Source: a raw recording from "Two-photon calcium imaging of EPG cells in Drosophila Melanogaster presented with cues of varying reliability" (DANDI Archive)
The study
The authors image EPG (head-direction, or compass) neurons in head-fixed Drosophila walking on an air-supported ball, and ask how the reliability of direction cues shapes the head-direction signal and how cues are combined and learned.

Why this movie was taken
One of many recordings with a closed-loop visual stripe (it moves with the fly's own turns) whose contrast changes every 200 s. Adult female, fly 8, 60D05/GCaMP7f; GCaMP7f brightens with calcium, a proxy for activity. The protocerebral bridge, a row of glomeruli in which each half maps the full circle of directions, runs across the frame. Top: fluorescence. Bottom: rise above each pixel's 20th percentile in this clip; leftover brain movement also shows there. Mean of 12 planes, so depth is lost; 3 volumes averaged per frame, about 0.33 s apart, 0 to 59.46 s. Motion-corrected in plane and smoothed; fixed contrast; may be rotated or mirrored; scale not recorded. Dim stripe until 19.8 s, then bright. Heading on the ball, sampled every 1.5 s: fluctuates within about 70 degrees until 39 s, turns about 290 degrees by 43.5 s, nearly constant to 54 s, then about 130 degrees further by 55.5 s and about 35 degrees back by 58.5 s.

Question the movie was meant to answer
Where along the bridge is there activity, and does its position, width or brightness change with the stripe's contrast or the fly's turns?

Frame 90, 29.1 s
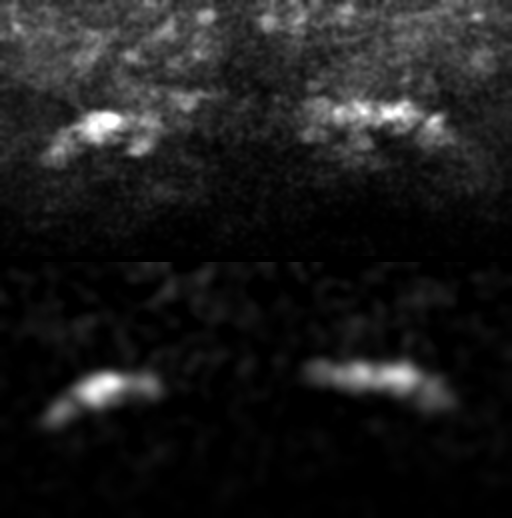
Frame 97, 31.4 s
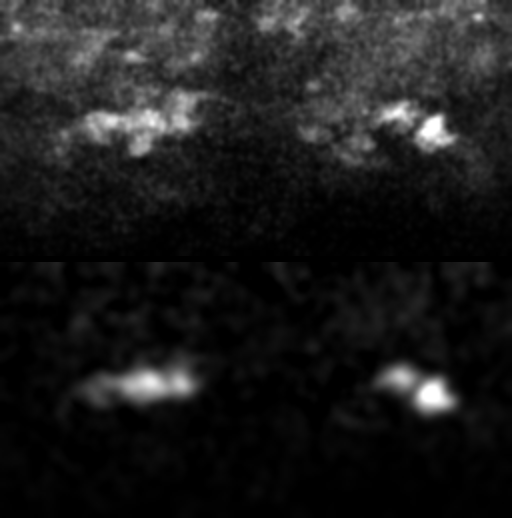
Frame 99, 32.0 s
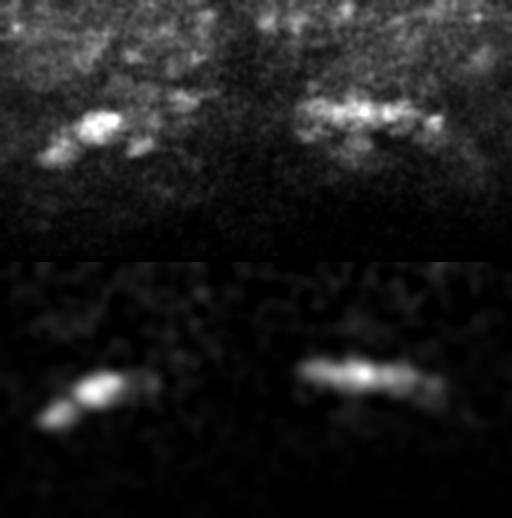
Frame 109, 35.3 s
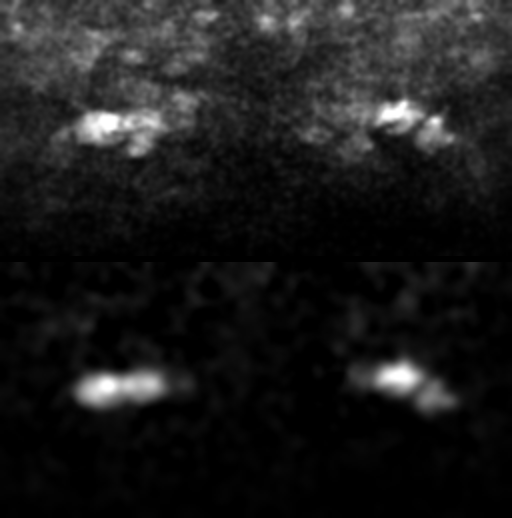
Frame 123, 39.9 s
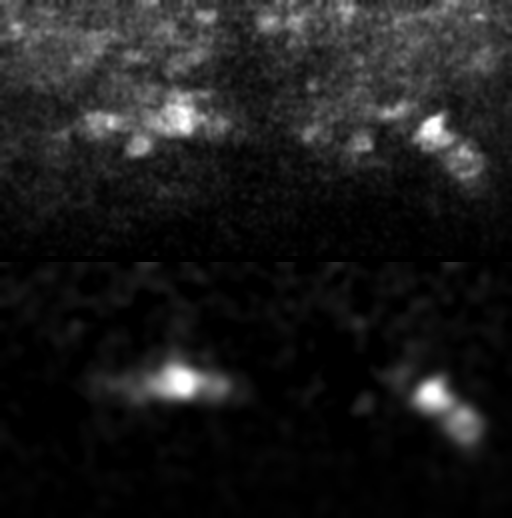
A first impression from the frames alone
The halves alternate between one peak and two shared peaks, as interleaved maps would predict. Seen: at 34.0 s the first half has one dominant glomerulus while the second shares activity between two. At 35.3 s the first shares between two while the second has one clear peak. At 35.6 s they swap back. Similar complementarity appears at 31.4 s, with a broad first bump and a single second peak, and at 55.2 s. Established: EPG wedges feeding the two bridge halves are interleaved on the ellipsoid body, so the two maps are offset by about half a glomerulus. Inference: much of the width asymmetry my notes put down to uneven sampling could be this half-step offset, so width in one half alone is a poor measure of heading certainty.

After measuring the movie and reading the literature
Two compass-map halves interlock by half a step
In six of six flies the two halves of the bridge sample compass direction about half a step apart, which is already published; the alternation of one peak against two that follows from this is seen at three moments here but is a modest effect, clear in three of six flies, and explains little of how wide the activity looks.

What speaks against the finding comes first. One of five cited moments, 31.4 s, is not complementary after gain normalisation. The negative left-right correlation of sharing is significant in two of six flies, and in this movie it runs from 0.00 to -0.27 depending on how each glomerulus is scaled. One cannot say that the halves alternate reliably in every fly.

Compass (EPG) neurons copy one heading bump into both halves of the protocerebral bridge. The swap in the quoted frames is there: at 34.0 s L5 alone against R4 and R5 nearly equal, at 35.3 s L5 and L4 against mainly R5, at 35.6 s the first arrangement again. Over this clip, sharing in each half is predicted by the phase of the other half alone, with phases like simulated half-step maps and opposite to aligned ones, at all four scalings (R2 0.07-0.28). Both halves pass this test in three of six flies (8, 6, 12); the others are partial, weak or absent.

The underlying map offset is firmer. The best single offset is -20 to -25 degrees in six of six flies. It survives jittered borders (79 of 90 refits at -22.5, none at zero or positive) and different tuning widths. Simulated aligned maps with uneven gain, bleed and three-volume averaging return zero. Depth overlap from averaging 12 planes was not simulated. The offset is seen; the alternate wiring behind it is established anatomy and untested here.

The reader's second inference, that much of the width asymmetry is this offset, is not supported. Left-minus-right full width at half maximum is not significantly tied to phase in any of six flies, and the two half widths rise and fall together in all six (r 0.31-0.81). Some weak width modulation exists (largest R2 0.12, fly 6), and merging the halves did not remove it here (R2 0.07). In simulation 45 degree sampling strongly changes the second-to-first ratio, FWHM by 2-8 degrees half-amplitude, and von Mises width hardly at all.

The basic biology is known. The connectome paper states the 22.5 degree shift, and that a bump at L5 pairs with one between R5 and R4, citing physiology; another reads EPG phase at a period of 8.5 glomeruli. The source passages read do not discuss it; Extended Data Fig. 1 could not be seen. What is left is a measured effect size. Verdict: a correct sighting of known anatomy, with an over-reaching warning about width.

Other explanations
1. Uneven gain between glomeruli mimics one peak against two. Explains 31.4 s and sets the size of the L/R correlation; against: the opposite-half phase stays half-step-like at all four scalings. About 15% as main cause of the core swap.
2. Aligned halves plus noise, bleed and averaging. Simulation returns 0 offset and opposite harmonic phases. About 2%.
3. Brain movement, depth projection or display. All 12 planes are averaged, so overlapping glomeruli mix; measured on the top panel with motion correction up to 2.1 raw px. Could blur sharing; a same-sign half-step in 6/6 is hard to get this way, but depth overlap itself was not simulated. About 3%.
4. True left-right differences in bump shape. Not excluded for the unexplained variance. About 5% for the core swap.

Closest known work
NEAREST, opened: PMC9477501 (Hulse 2021). States that 16 EPG wedges alternate left and right, that the right bump is shifted 22.5 degrees, that a bump centred at L5 pairs with one centred between R5 and R4, and that the shift 'has been observed experimentally' (Lyu 2020). SAME: offset, sign and the one-against-between picture. LEFT AS NEW: only the size of the sharing effect and the small effect on width in these recordings. Lyu 2020 was not found by search and not opened.
PMC10881393 (opened): EPG phase from a Fourier period of 8.5 glomeruli across 16, which agrees with the half-step (inference). DIFFERS: no width analysis in the passages read.
PMC5440168 (opened): EPG bumps on both bridge sides, half-widths about 2 glomeruli, moving in parallel. DIFFERS: the offset reported is P-EN against E-PG.
PMC11537979 (opened): discreteness and bump width in small ring networks; mainly theory.

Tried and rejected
NMF segmentation gave merged or spurious parts (an earlier version crashed); replaced by correlation borders along the bridge. Phase-gradient peaks over-segmented. Borders were partly hand-chosen to give 16; flies 3 and 10 are uncertain. Phase from both halves together is circular for sharing, so only the opposite-half test is used.
Results against the reading that no width phase-dependence exists: von Mises L in fly 6 (R2 0.12, p 0.010), in fly 3 (0.03, p 0.042) and the main movie; resultant length in fly 10 (0.09 and 0.09, p 0.002 and 0.034) and fly 6 R (0.11, p 0.026); FWHM mean in fly 3 (0.03, p 0.035). Merged sharing in fly 6 still has R2 0.06, p 0.030. Many width tests were run uncorrected, so a few such p values are expected.
A contrast effect on one-half width (main FWHM 112 to 88 and 118 to 98 deg, dim to bright) is one switch confounded by heading; not claimed.

